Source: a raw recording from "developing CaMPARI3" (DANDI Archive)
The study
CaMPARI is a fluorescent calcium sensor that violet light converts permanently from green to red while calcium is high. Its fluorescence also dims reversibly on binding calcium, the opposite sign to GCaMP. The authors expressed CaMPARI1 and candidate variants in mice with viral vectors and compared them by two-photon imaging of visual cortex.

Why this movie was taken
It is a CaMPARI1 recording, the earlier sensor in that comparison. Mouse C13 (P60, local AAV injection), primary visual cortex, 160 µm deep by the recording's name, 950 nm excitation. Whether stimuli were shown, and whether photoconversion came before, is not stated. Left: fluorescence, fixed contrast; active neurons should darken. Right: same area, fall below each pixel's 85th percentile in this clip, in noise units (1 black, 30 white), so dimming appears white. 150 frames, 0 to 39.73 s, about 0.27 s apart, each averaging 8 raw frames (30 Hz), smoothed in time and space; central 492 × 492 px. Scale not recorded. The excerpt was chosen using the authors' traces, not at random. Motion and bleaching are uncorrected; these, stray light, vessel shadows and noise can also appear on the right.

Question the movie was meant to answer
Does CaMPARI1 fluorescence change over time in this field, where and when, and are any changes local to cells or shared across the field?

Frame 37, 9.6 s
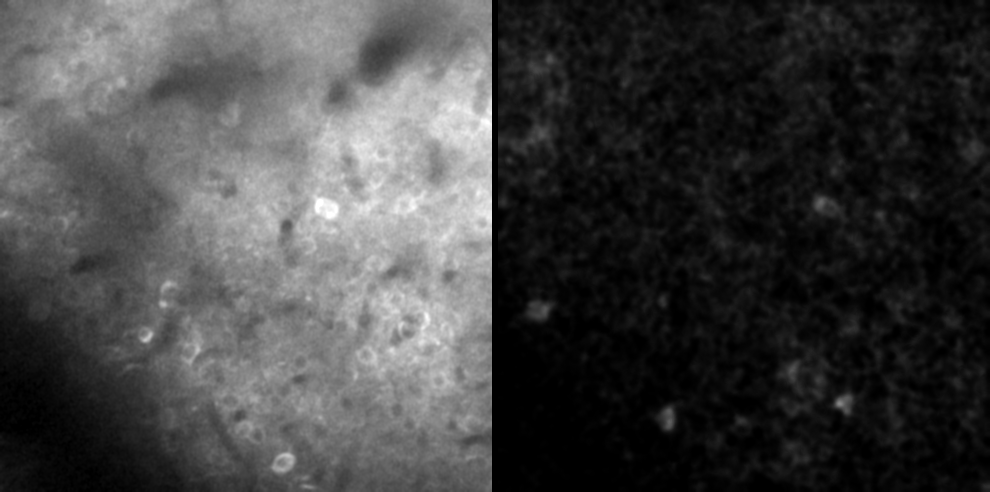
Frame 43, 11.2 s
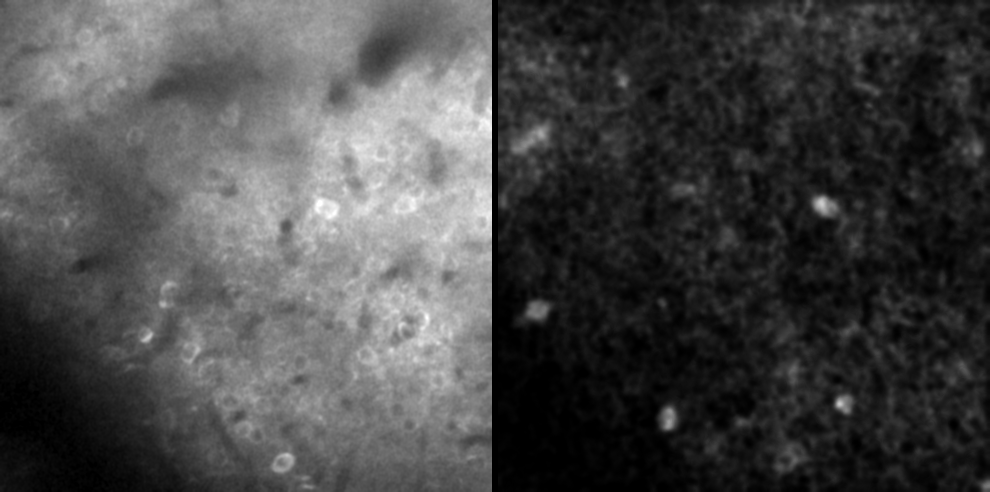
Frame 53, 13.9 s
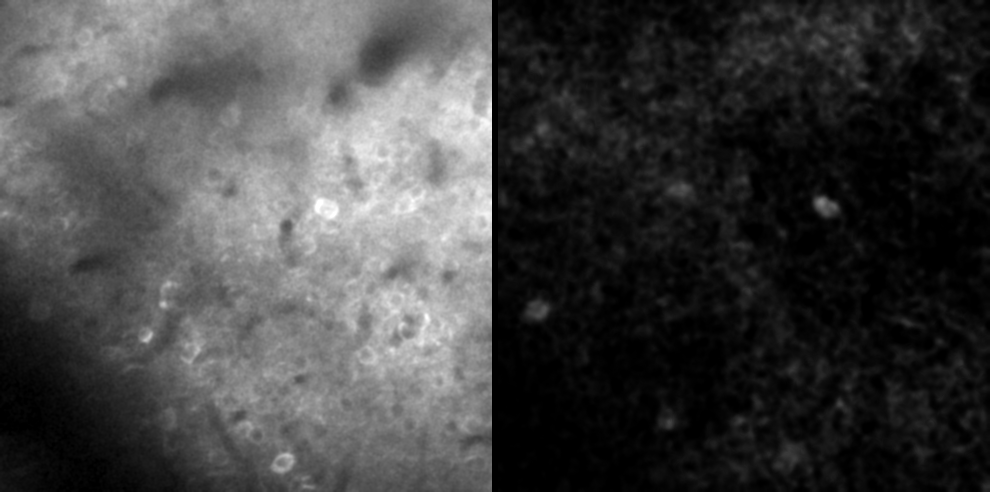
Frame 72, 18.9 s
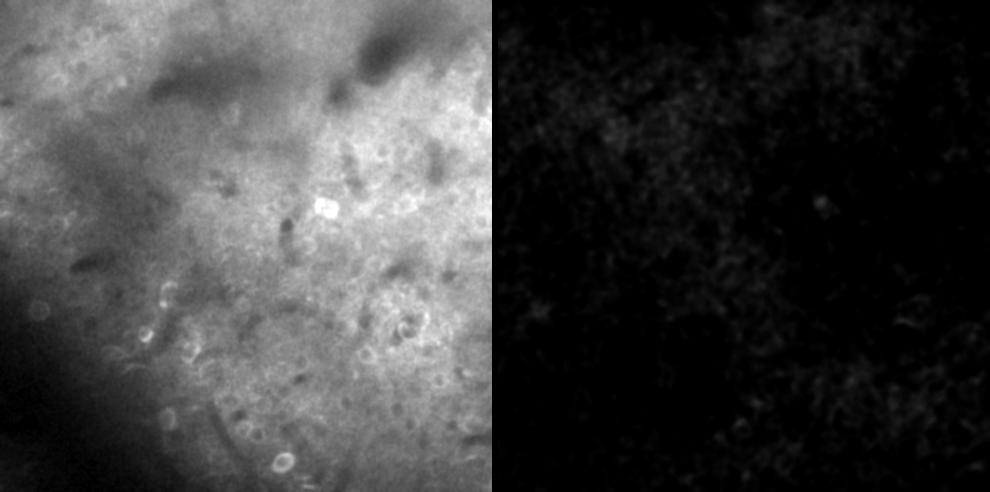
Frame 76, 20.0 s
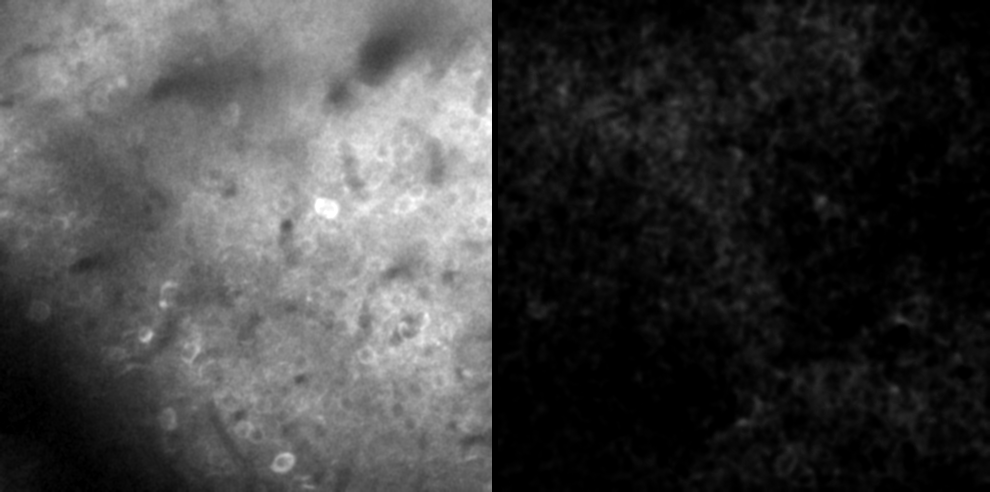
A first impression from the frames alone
Each shared response recruits a different set of strongly dimming neurons. The small dark-centred cell stands out only in the first episode, around 10–12 s. The lower-right cell and the weakly labelled ring stand out only in the second. The lower-left ring stands out only in the third, around 34–35 s. The bottom ring is strong in the second and third. Several of these losses follow the cytoplasmic ring and the outline returns. A repeated focal shift should affect the same cells each time. Direction tuning is a plausible but untested explanation, and variable spiking from trial to trial is another.

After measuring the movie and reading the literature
Different neurons answer successive timed dimming episodes
In this mouse visual-cortex movie the whole field dims about every 12 seconds, on a clock shared with five other recordings, and each dimming involves a partly different set of neurons; known tuning to different visual stimuli is the likeliest but untested reason.

One limit comes first. Whether a cell's preference repeats cannot be tested: no clip holds a second full cycle of directions and the order is not stored. What is seen is that different cells dim in different episodes. Why is inferred.

CaMPARI1 dims when calcium rises. Four of the reader's five named cells behave as described and one is marginal. After dividing by neuropil, a small dark-centred cell loses 8.5% only in the first episode, a faint ring 8.0% only in the second and a lower-left ring 5.8% only in the third, against patch noise under 1%. Other cells, such as the left ring, recur with graded strength, so the sets overlap.

Because sites chosen at their peak look selective, I chose them in the early part of a trial and scored them in the later part. In this movie 6 of 6 replicated and 4 of 6 were selective for their trial; over six movies 16 of 18 replicated and 12 of 18 were selective. The main movie's third trial could not enter this test.

Movement is unlikely: shifts are at most 0.3 px, a soma-shaped loss fits far better in the single-episode cells, and seven other rings change by -1.0 to +2.0%. Axial shift was tested only by such proxies.

Field falls follow a clock. They occur within 25 frames of the same point of a 360-frame cycle at 19 of 20 expected times, in six recordings from four subjects. A free scan gave 358 frames; without this movie p is 0.002, and without the stimulus-labelled movie too 0.013. Against this, ten more falls lie off the clock, eight clustered at phase 153-184, unexplained. Spontaneous events would not share a phase from recording start, so timed stimulation is likely.

Could processing have made this? Left-panel fluorescence was used, so the dimming display and its 85th-percentile baseline did not. Averaging 8 frames and 0.4 s smoothing blur timing but cannot move a dip between episodes 12 s apart. Clipping affects only the saturated body. Excerpts were placed on the clearest local dip, so response frequency is biased upwards; they were not placed by clock phase. Two adjacent parts of one trial are not separate trials, so the held-out test shows reality, not tuning.

The nearest opened paper, PMC9871923, used CaMPARI1 in V1 with eight directions, 4 s each and 4 or 8 s gray, and reported tuned and oriented dimming cells. If this dataset used the 8 s version, successive episodes are different directions and differing sets are ordinary tuning (about 70%). Variable firing remains possible, and 9640 frames does not match five repeats. What is new is only the recovered clock. The dataset's own paper was not found. The decisive test is the full file: does each cell's response repeat every eight trials?

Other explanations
1. Trial-to-trial variability, adaptation or brain state under identical repeats. For: each condition seen at most once; several cells are weaker in trial 3. Against: cells of opposite preference, so a common gain is not enough; independent cell variability is not excluded. About 25% as main cause.
2. Focus or tissue motion. For: uncorrected movie, tiny shift tied to the episodes; fine-structure changes outside responding cells correlate weakly between episodes (r 0.14-0.27), so a small repeated displacement or shared dimming pattern exists. Against: shifts under 0.3 px, other rings steady (-1.0 to +2.0%), soma-shaped loss. Axial shift is tested only by these proxies. About 3%.
3. Stray light, vessel shading, bleaching. For: field falls of 4-7%. Against: neuropil division leaves the cell losses; a monitor would brighten; bleaching does not recover. Under 2% for the cell differences; blood absorption could add to the shared part.
4. Spontaneous events. For: 10 off-clock falls. Against: 19 of 20 clocked falls. About 3% for the shared episodes.

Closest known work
PMC9871923 (opened) is nearest: CaMPARI1 in mouse V1, layer 2/3, 950 nm, 30 Hz, 512x512, gratings in 8 directions for 4 s with 4 or 8 s gray; cells dim; 12.5% tuned (stimulus-responsive), 8.6% oriented. Figure 4A caption says it shows traces of tuned and oriented cells (figure not seen). Differs: five repeats tested by ANOVA; no trial-by-trial change of responding set in the passages read.
What is left as new: only the recovery of a shared roughly 12 s clock from files without stimulus times, a fact about this dataset rather than biology.
PMC6202339 (opened): CaMPARI2 in V1, eight directions, selective and broad example cells.
PMC10570384 (opening only): large-scale CaMPARI recording; not this test.
PMC7018721 (opening only): natural images represented by sparse, variable V1 populations; relevant to the variability rival.

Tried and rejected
- 8 s clock (40 x 8 s reading of 9640 frames): coherence 0.06-0.12 per movie, phases scattered.
- Map correlation as proof of different sets: within-trial 0.43-0.55 and between-trial 0.25-0.38 in the main movie, but not clearly separated in rec_15977343 (-0.00, 0.27 against 0.11, 0.16), rec_15977342 (0.20-0.28 against 0.10-0.31) or rec_15977576 (0.17-0.75 against -0.01 to 0.53). Dropped as evidence.
- Matching cells to rec_15977338 (same mouse): field looks different by eye, not formally registered.
- Motion/defocus: does not explain the single-episode cells. It does about as well as the soma model for saturated body, and for other cells in episodes when they do not respond.
- CaMPARI3 cell: -12.1, -3.2, -3.1, -5.6, -13.3% over five trials; direction order unknown, so suggestive only.
- Failures: rec_15977333 has 3 opposite-sign peaks and one site with held-out z -2.6; rec_15977343's one site fails at 2.7. Brightening peaks elsewhere in the cycle (up to 18) are expected for recovery but were not checked one by one.

